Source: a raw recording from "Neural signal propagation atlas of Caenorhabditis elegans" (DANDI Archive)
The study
The authors activate single head neurons of immobilized, awake C. elegans one at a time with a cell-sized two-photon spot, usually about every 30 s, while imaging calcium across the head, to measure how activity passes between neurons and compare this with the anatomical wiring.

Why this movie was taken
It is a 59 s excerpt of one of many recordings collected for the atlas, not chosen for what it shows. The animal is a young adult of wild-type background (AML462), with nuclear GCaMP6s (brighter when calcium rises) and the light-activated actuator GUR-3/PRDX-2 in its neurons. Left: fluorescence; small spots are neuronal nuclei, much larger blobs probably are not neurons. Right: change from the first 7 s, orange up, blue down, saturating at ±87%. A ring marks the laser's aim from 3 s before each pulse, red during it: SMBVL at 7.3–7.8 s and an unidentified neuron at 38.1–38.6 s. Each frame is a maximum projection of about 25 planes, 2 per second, so depth is lost. Motion and bleaching are uncorrected; movement gives paired orange and blue edges, and a flash only during a pulse can be laser artefact. Scale not recorded; the view may be rotated or mirrored.

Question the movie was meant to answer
Does calcium change in the targeted neuron or in other neurons around each pulse, and if so where, when and in which direction?

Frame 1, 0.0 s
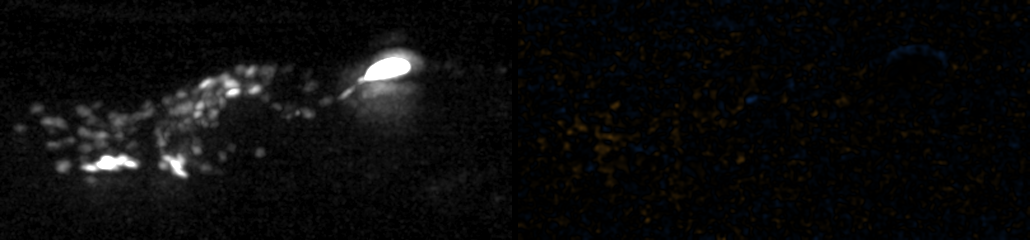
The head nervous system of this worm is awake but not yet stimulated. Its neurons sit in ganglia around the nerve ring, where they exchange signals through chemical synapses and gap junctions, and also through diffusing neuropeptides. Most *C. elegans* neurons are known to use graded voltage changes, with calcium entering through voltage-gated channels, so nuclear GCaMP6s gives a slightly delayed readout of depolarization. The small spots are these nuclei, packed into clusters; the very bright elongated body beyond them, with its tapering end, is probably not a neuron.

The first pulse will target SMBVL, a cholinergic motor neuron that innervates head muscle and helps set head-bend amplitude. Light acting on GUR-3/PRDX-2 should excite it, testing whether its calcium rises and whether its partners follow, up or down.

For now the network is near its resting baseline. Nuclei show only weak, scattered differences from their own first-seven-second average. Many in the cluster farthest from the large bright body sit slightly above it, which could be slow bleaching as easily as activity. One nucleus in the middle cluster sits slightly below its average, so its calcium may rise over the coming seconds, though a small shift in position could look the same.

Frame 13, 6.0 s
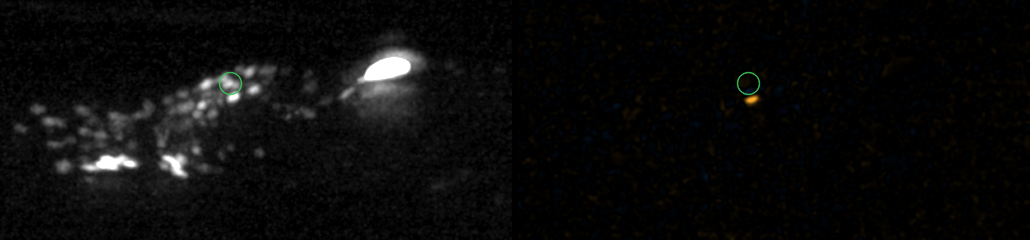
The head network is still running without stimulation, and SMBVL, now targeted, stays close to its baseline with the pulse not yet delivered. The clearest change is in a bright nucleus just outside the aim. It leaves its usual place for a single volume at 2.5 s, is back by 3 s, and is out of place again at 6 s; the change signal therefore shows a gain beside a loss at 2.5–3 s, reverses by 3.5–4 s, and gives a strong gain at 6 s.

A cell that jumps and returns within half a second is being displaced, because nuclear GCaMP6s usually rises and decays over seconds. Most other nuclei barely move. Since the planes of each volume are scanned one after another, a brief jerk of the head could shift only the nuclei in the few planes being scanned; a twitch or pharyngeal pumping is one guess. Either way it precedes the laser and cannot be evoked.

I would now drop my forecast of rising calcium in this nucleus. The faint excess in the far cluster also flickered away within a second, which argues against bleaching.

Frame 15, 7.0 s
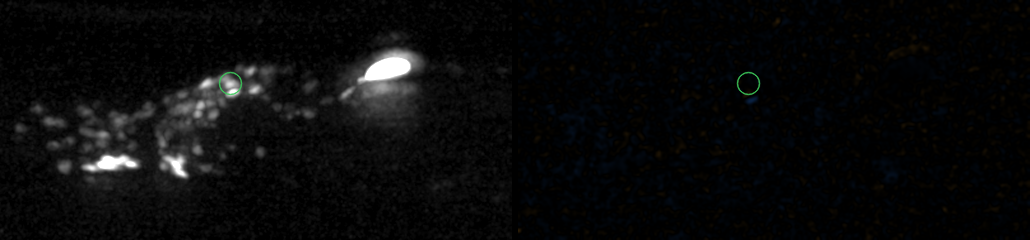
SMBVL is still at its resting level 0.3 s before its pulse, and no nucleus in the head shows a convincing calcium rise. The active-looking neighbour is changing position rather than firing: its bright nucleus lies just outside the aim at 6 s, and by 6.5 s it is back against the edge of the aim, where it stays at 7 s. The change signal averages each volume with the one before, so it keeps a strong gain at 6.5 s and shows only slight loss at 7 s. Nuclear GCaMP6s would not normally clear that fast, and the same one-volume jump happened at 2.5 s.

A faint gain along one rim of the large bright body at 6.5 s, weaker at 7 s, hints that other tissue shifted slightly too. With this neighbour lying so close to SMBVL, a flash there during the pulse could be spillover or off-target activation instead of a signal passed on by SMBVL.

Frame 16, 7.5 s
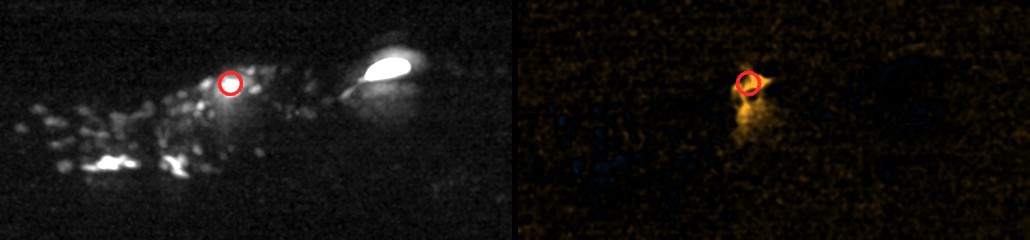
SMBVL is now under the laser, 0.2 s into its pulse, and GUR-3/PRDX-2 should be starting to depolarize it. In other work PRDX-2 is needed for hydrogen peroxide to excite GUR-3-bearing neurons and is proposed to relay the oxidant to the GUR-3 receptor (PMC9521893). Calcium must then enter and reach the nucleus, so a nuclear GCaMP6s response would probably only be beginning.

The sudden gain is therefore mostly laser-driven light, not yet a readable calcium response. It saturates in and beside the target but also spreads as a diffuse plume across tissue between nuclei, where a nuclear sensor should report little. Several nuclei, including the bright neighbour at the edge of the aim, stay as dark gaps within it, as expected if added light is a small fraction of their own fluorescence. A faint gain reaches even empty background.

No partner neuron has convincingly responded. If SMBVL was excited, a nucleus-sized gain should outlast the pulse.

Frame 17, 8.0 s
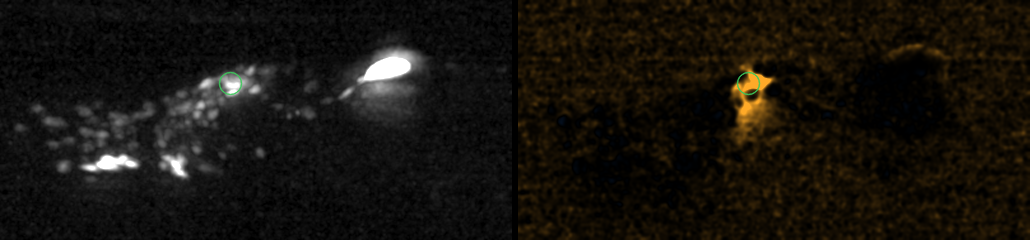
SMBVL is 0.2 s past the end of its pulse, and the laser-driven light is retreating, leaving brightness around the target that could include the start of its calcium response. In the fluorescence, the plume between nuclei has nearly gone, while a compact bright patch persists inside the aim, with some glow beside it. The change signal still shows the plume, probably because it trails the fluorescence, as it did before the pulse. Its gain now fills more of the aim, while the neighbour at the edge remains a gap, so that cell shows no clear activation.

Depolarization through GUR-3/PRDX-2 could be admitting calcium by now, but this volume may also have caught the last of the pulse. Only persistence would separate the two.

No partner has convincingly answered. Two nuclei in the adjacent cluster look brighter, but another beside them dims and the change signal shows no gain there. The faint gain across empty background, with a shadow at the large body, cannot be neuronal.

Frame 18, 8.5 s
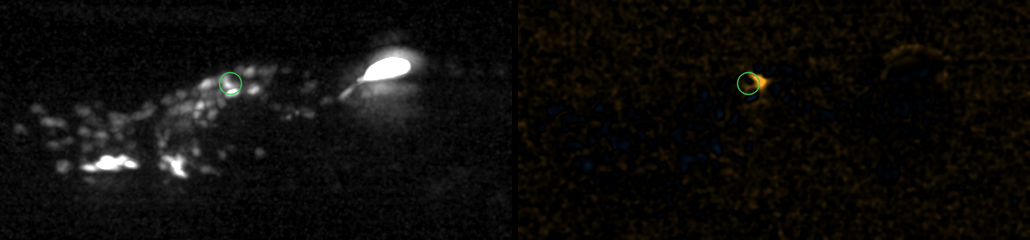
SMBVL, or the nucleus nearest the centre of its aim, has lost about half its fluorescence 0.7 s after the pulse. The fluorescence shows a dark gap where a lit nucleus lay before the pulse; the change signal looks near baseline there only because it still averages in the previous, laser-lit volume. GCaMP6s does not normally release calcium that fast and no other nucleus shows such a step, so the two-photon spot has probably bleached the sensor in the cell it hit. That loss shows that the beam reached its target, and it would hide the beginning of a calcium rise.

The plume has vanished, so most of the gain at 7.5 and 8.0 s was laser-driven light. A compact, wedge-shaped gain survives at the aim's edge and just outside it. It lies where the laser light was strong and is shrinking, so the trailing change signal is probably clearing, although an early rise in an adjacent neuron remains possible.

The bright neighbour at the aim's edge and several nearby nuclei dip faintly, too weakly to call inhibition. No partner has convincingly responded.

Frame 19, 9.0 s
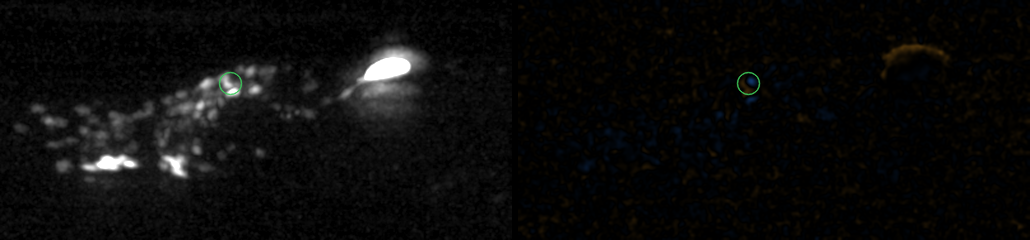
The nucleus at the centre of SMBVL's aim stays about half as bright as before its pulse, now 1.2 s past, and no calcium rise has emerged over that loss. The drop arrived within one volume of the laser, is confined to the aim and holds steady, while bright nuclei around it keep their brightness and have hardly moved. This fits bleaching of GCaMP6s in the cell that was hit better than displacement or a fall in calcium, and makes that cell the likeliest SMBVL.

The compact gain at the aim's edge has vanished within half a second. Nuclear GCaMP6s would normally decay over seconds, so it was most likely the last laser-driven light clearing from the change signal. A faint crescent of gain beside the dimmed nucleus is too weak to interpret.

The large bright body moves slightly, because its gain has sharpened into an arc along one rim. SMBVL drives head muscle, but a similar rim gain preceded the pulse, so I would not call this an evoked contraction. Weak dips scattered through the ganglia persist without a clear responding partner.

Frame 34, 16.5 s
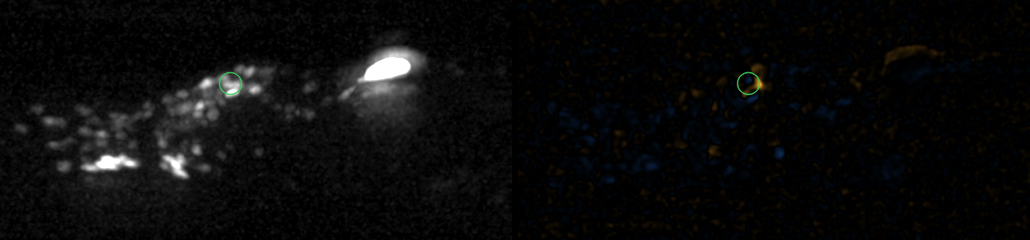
Neurons at and beside SMBVL's aim have begun a slow calcium rise, starting about 3–4 s after the pulse and far too late to be laser light. A nucleus at the aim's edge, on the side of the large body, starts up at about 11 s, is some 30% above its pre-pulse level at 12–13 s and about 50% above by 15–16.5 s; a second nucleus just outside the aim is up by nearly 40% at 15–16.5 s. Bright nuclei close by stay within about 5%, and the local shift is too small to produce changes this large. A shift in depth affecting only these cells remains possible. In other worms of this dataset, aimed neurons also often rise gradually over several seconds, so delayed activation is plausible.

The dimmed nucleus at the aim's centre is meanwhile recovering, from half to about four-fifths of its earlier brightness. Rising calcium or fresh sensor exchanging into the nucleus could each do this. Whether SMBVL is that cell or the edge nucleus cannot be settled in projection, and the edge nucleus may be an off-target or downstream neighbour.

The far ganglia fade gradually, and one isolated nucleus dims more clearly at 16–16.5 s; neither establishes inhibition.

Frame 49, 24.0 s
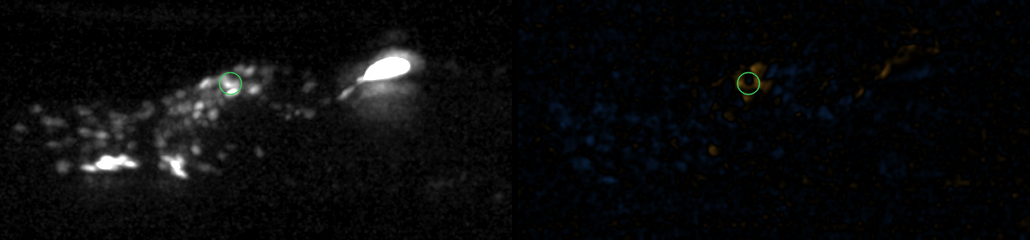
The calcium rise around SMBVL's aim is sustained and involves several cells. The edge nucleus holds 45–50% above its pre-pulse level through 23 s, the nucleus just outside climbs to about 60%, and from about 18 s another nucleus inside the aim, away from the large body, gains nearly 20%. Nearby bright nuclei stay flat within about 5%, so slow displacement cannot explain it, although depth is unresolved. Clustering around the aim suggests a response to SMBVL's pulse, either in SMBVL itself, in neighbours caught by the light, or in cells coupled to it.

The dimmed nucleus at the aim's centre returns close to its earlier brightness by 22–24 s, so the pulse did not destroy its signal for good; recovering sensor or rising calcium would look alike. The bright neighbour's appearance outside the aim at 19 s lasts one volume and is another jerk.

Behind the aim, on the side away from the large body, a nucleus has gained some 15%. One nucleus near the bright lower cells is raised at 23–24 s, but it flickers. Far-ganglion nuclei have lost about a fifth while those near SMBVL have not, so uniform bleaching cannot be the whole cause; depth drift or falling calcium could contribute.

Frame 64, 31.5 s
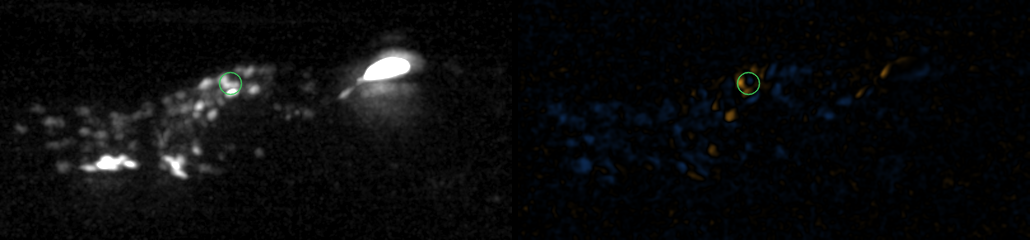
The responses around SMBVL are now separating in time, as calcium signals in different cells would. The edge nucleus falls back from nearly 50% to about 20% above its pre-pulse level by 29–30 s and the nucleus just outside starts to decline, while the in-aim nucleus away from the large body keeps climbing to about 30%. Falling calcium entry and GCaMP6s unbinding would give the decays. Displacement is growing and sharpens paired gain and loss here, but unchanged neighbouring nuclei show that it is not the main cause.

A neuron in the cluster just behind the aim is in a steady, slower rise. Its gain of about 20% is a single nucleus-sized spot without an equally strong loss, and it has been building since roughly 12–18 s. That start, some 5–10 s after the pulse, leaves open a slow response, for example through neuropeptides, as well as spontaneous activity. The nucleus near the lower cells still fades and returns, so I would not call it active.

The large body gains at its tapering end and loses at its far side, suggesting displacement toward the ganglia. Far-ganglion losses deepen to about a quarter without singling out a cell.

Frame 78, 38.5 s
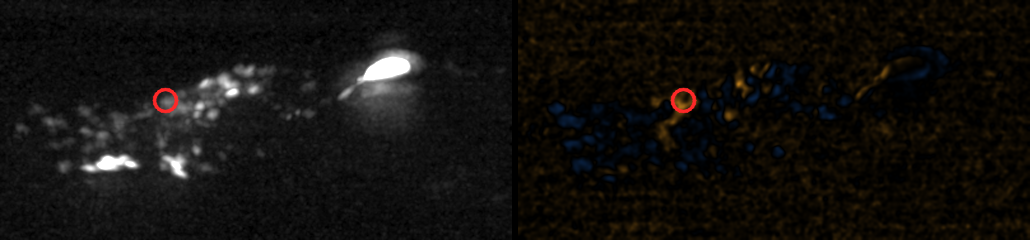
A second, unidentified neuron is now under the laser, 0.4 s into its pulse, after staying near baseline through 37.5 s. Its GUR-3/PRDX-2 should be starting to depolarize it, but the gain is probably mostly laser-driven light. It appears at once in the aim, in a patch beside it and along a band reaching toward the bright lower cells, and even empty background brightens. The band may be neuropil or other tissue crossed by the beam; its shape is not that of separate nuclei, so I would not read it as signal spreading to partners.

Behind SMBVL, the slow riser is still climbing, about 25% above its starting level before this pulse, so this pulse did not start it. The nucleus near the lower cells is already raised on average and keeps flickering, strong at 37.5 s and weak a second later. Around SMBVL, the edge nucleus has returned to baseline, completing a rise and fall of about 25 s, while the one just outside the aim and the one inside remain raised. Drift now adds streaks of gain and loss there. Far-ganglion losses reach about 30% without selective inhibition.

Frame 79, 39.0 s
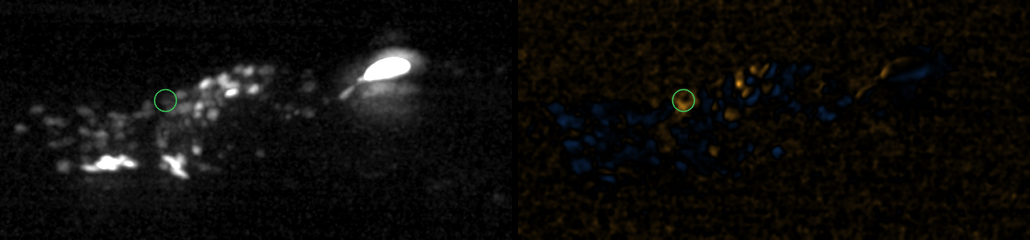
The second target shows no calcium response 0.4 s after its pulse. In the fluorescence, the glow that filled the aim at 38.5 s has already collapsed to its earlier level, with no distinct bright nucleus. The change signal still shows a gain there only because it averages in the previous, laser-lit volume. Calcium entering through depolarization would need time to reach the nucleus, so a response may simply not have developed yet.

The band toward the bright lower cells has faded to a trace in the change signal and is gone from the fluorescence, which fits light in tissue along the beam, not activity passing to partners.

One nucleus beside those lower cells shows a slight gain. It is the flickering nucleus that was already raised before this pulse, so the gain is probably not evoked. The slowly rising nucleus behind SMBVL remains raised, and shallow losses across the far ganglia are unchanged.

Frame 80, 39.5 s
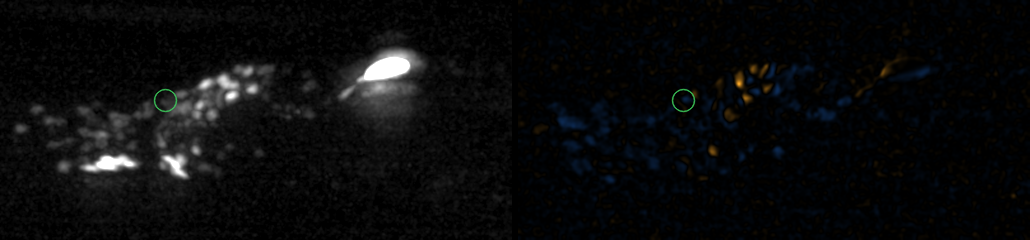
The second target has no calcium rise yet, 0.9 s past its pulse, and its sensor has probably been bleached instead. The gain that filled its aim at 39.0 s is gone within half a second, far faster than nuclear GCaMP6s would normally decay, so it was laser-driven light. A nucleus-sized loss of about 40% now sits in the aim, as one did after SMBVL's pulse. Because the loss coincides with the laser and its surroundings are steady, bleaching explains it better than displacement, and it marks the cell that was hit. A calcium rise starting now would first have to overcome that loss. The haze over empty background and the last of the band cleared at the same moment, which supports the laser-light reading.

The nucleus beside the bright lower cells keeps its gain, but no more than it had shown before the pulse, so it is not a convincing partner. Around SMBVL, the nuclei still raised from earlier show stronger gains, beside losses and with a one-volume jump of the bright neighbour, so movement has been added to activity that preceded this pulse.

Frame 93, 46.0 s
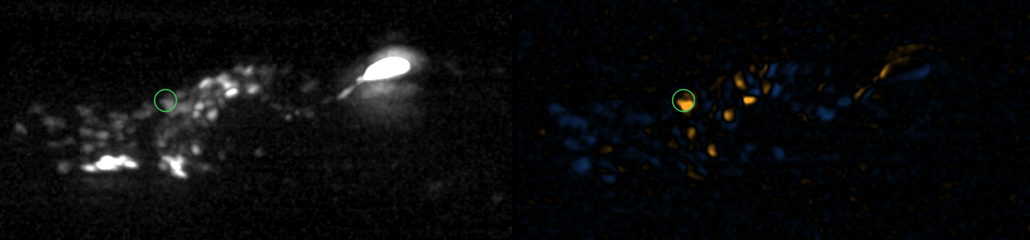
The second target, or a neuron overlapping it, has begun a strong calcium rise a few seconds after its pulse. The dimmed nucleus marks the aim through 41.5 s, with only a trace of gain beside it; the gain is clear by 42–43 s, half grown by about 44 s, and by 45–46 s the fluorescence there is 2.5 to 3 times its earlier level. Such a build-up suits nuclear GCaMP6s and cannot be laser light. No equally strong loss lies beside it, so displacement explains it poorly.

The lag of 3–4 s is similar to that of the rise at SMBVL's aim, and aimed neurons in other worms of this dataset also often rise late. Slow GUR-3/PRDX-2 signalling is therefore the likeliest cause, but one pulse cannot exclude delayed network input or spontaneous activity.

A nucleus between the target and the bright lower cells begins to gain at about 43–44 s, roughly a second behind the target. In the far ganglia, one dim nucleus brightens from about 41 s after fading until then; it flickers, so it is only a tentative partner. The nucleus beside the lower cells keeps flickering. Near SMBVL, a saturating gain at 45.5–46 s is the bright neighbour jumping for one volume.

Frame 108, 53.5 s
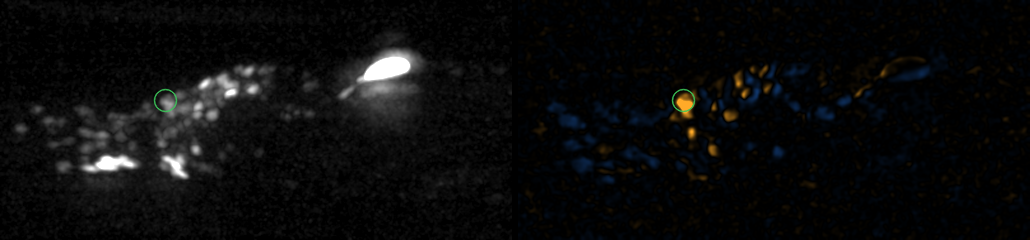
The second target, or a neuron overlapping it, holds its calcium high nearly 15 s after the pulse, so this is a sustained response rather than a brief transient. The change signal saturates, but the fluorescence does not: it levels off at about three times the pre-pulse level from 47 s. No matching loss lies alongside, which argues against displacement. Continuing calcium entry probably maintains this, through lingering GUR-3/PRDX-2 signalling or a prolonged depolarization; network or spontaneous drive remains possible.

A lobe just outside the aim, toward the lower cells, has been brightening since about 45 s and has doubled by 53.5 s. It keeps climbing while the target is level, so it is probably a separate neighbouring nucleus rather than spreading glow.

The nucleus between the target and the bright lower cells reaches about two and a half times its earlier level by 50–52 s. Rising after the target began, it is now the best candidate partner, though shared input would look the same. The far-ganglion nucleus that brightened from 41 s stays raised on average, while the nucleus beside the lower cells keeps fading and returning.

Behind SMBVL, the slow riser climbs further, independently of this pulse.

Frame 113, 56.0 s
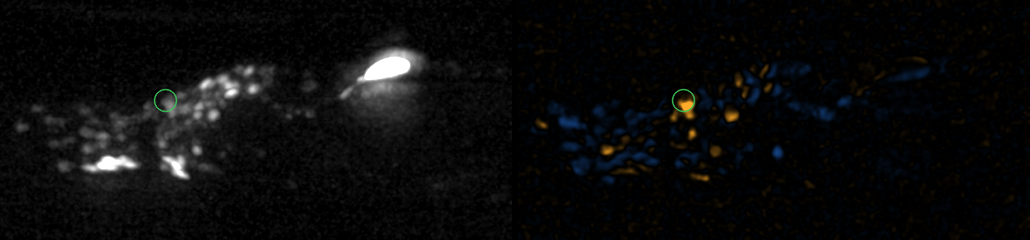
The second target, or a neuron overlapping it, still has high calcium more than 17 s after its pulse. Its fluorescence fluctuates around three times the pre-pulse level with no clear decay yet, so calcium entry is probably still balancing removal. The raised area inside the aim looks smaller between 54 and 54.5 s, but the core does not fade with it, and a slight shift would be enough. The lobe just outside the aim holds at about double its earlier brightness, which again suggests a second active nucleus there.

The nucleus between the target and the lower cells has eased slightly from its peak but remains more than twice as bright as before, so it is still the best candidate partner without proving a connection. The one beside the lower cells weakens and recovers again. Behind SMBVL, the slow riser stays high, having started before this pulse.

In the far ganglia, the nucleus that brightened from 41 s is strong at 56 s. Gain–loss pairs sharpening along the bright mass beneath it show movement, yet it stays in place and its average level has kept rising, so activity is at least as likely. One isolated nucleus stays compactly dim; a calcium fall is possible, as is bleaching or loss of focus.

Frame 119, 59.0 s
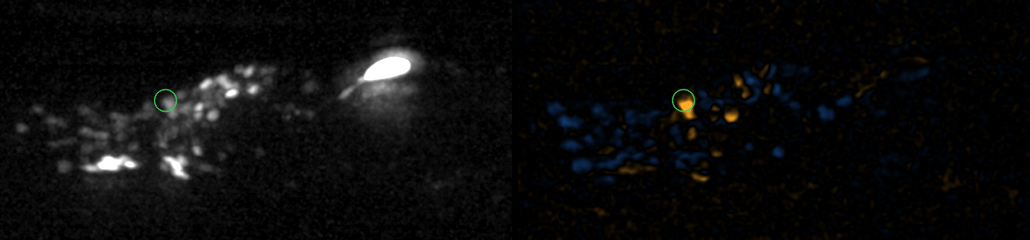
The second target, or a neuron overlapping it, keeps its calcium high more than 20 s after its pulse. Its fluorescence stays near three times the pre-pulse level, at most a few per cent lower than at 48–54 s, so any decay has barely begun. Sustained depolarization with continuing calcium entry probably maintains it. The lobe just outside the aim, toward the lower cells, is still at least doubled, so a neighbouring cell is probably active too. Network or spontaneous drive remains possible for both.

The nucleus between the target and the lower cells has eased from its peak at 50–52 s but is still about twice its earlier level; its dip at 58.5 s lasts one volume, so it remains a candidate partner. The nucleus beside the lower cells flickers as before. Behind SMBVL, the slow riser reaches its highest level, about 50% above its start.

The far-ganglion nucleus that brightened from 41 s is still raised on average but weak at 59 s; flicker this fast points to depth sampling on top of any calcium change. The isolated nucleus is at its dimmest, about 60% down, so inhibition, bleaching and loss of focus all remain open. The movie therefore shows a probable delayed response at both aims and no proven partner.

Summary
Head neurons signal through synapses, gap junctions and diffusing peptides. Light on GUR-3/PRDX-2 should depolarize one neuron, and nuclear GCaMP6s reports calcium after a short lag. Before stimulation (0–7 s) the network stayed near baseline, apart from one-volume jerks of a bright nucleus beside SMBVL. SMBVL's pulse gave a flash of laser light (7.5–8.0 s) and left the nucleus at the aim's centre about half as bright, probably bleached; it recovered by 22–24 s. From about 11 s a nucleus at the aim's edge rose by about 50% and returned to baseline by 37 s; one just outside and another inside the aim rose later and longer. A neuron behind the aim climbed slowly from about 12–18 s to the end. The second pulse also left a dimmed nucleus in its aim, and from about 42 s the target or an overlapping neuron brightened about threefold and stayed high to 59 s. Far-ganglion nuclei faded by up to about 40%, while bright nuclei near SMBVL did not, so uniform bleaching is not the whole cause.

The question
Partly answered. After both pulses, calcium probably increased at the aim with a lag of 3–4 s: modestly and transiently in nuclei at and beside SMBVL's aim (11–37 s and longer), strongly and lastingly at the second target (42–59 s). Small in-plane shifts cannot produce these changes, but movement in depth is not excluded. At SMBVL's aim, which rising nucleus is SMBVL, and whether the others are off-target or coupled cells, cannot be decided from a projection; one pulse each cannot prove causation. No partner is proven. The best candidates follow the second pulse: a nucleus between the target and the bright lower cells (from about 43–44 s, peaking at 50–52 s), a lobe just outside the aim (from about 45 s), and a flickering far-ganglion nucleus (from about 41 s). A nucleus beside the lower cells was already raised earlier, so its gain is probably not evoked. No decrease is securely inhibition.

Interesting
1. Both aims respond late, and the second stays high. Slow actuator signalling is likely, since aimed neurons in other worms of this dataset also often rise over seconds; a prolonged depolarized state or network input could sustain the second. I am confident of the second rise, moderately of SMBVL's, and less of the cause. Repeated pulses, sham pulses and a strain lacking GUR-3/PRDX-2 would test this, and blocking transmission would test network input.

2. The neuron behind SMBVL climbs steadily to about 50% above its start, beginning 5–10 s after SMBVL's pulse and unaffected by the second. It may be answering SMBVL slowly through peptides, or be spontaneously active. I am moderately confident that it is active, and undecided on the cause. Identifying it with NeuroPAL, recording without stimulation and testing *unc-31* mutants, which have impaired dense-core vesicle release (PMC12088594), would help.

3. One isolated nucleus dims by about 60% over the movie. Its calcium may be falling from a tonically high level, but bleaching or movement out of focus is equally plausible, so confidence is low. Tracking it in 3D against a calcium-independent red nuclear marker would decide.

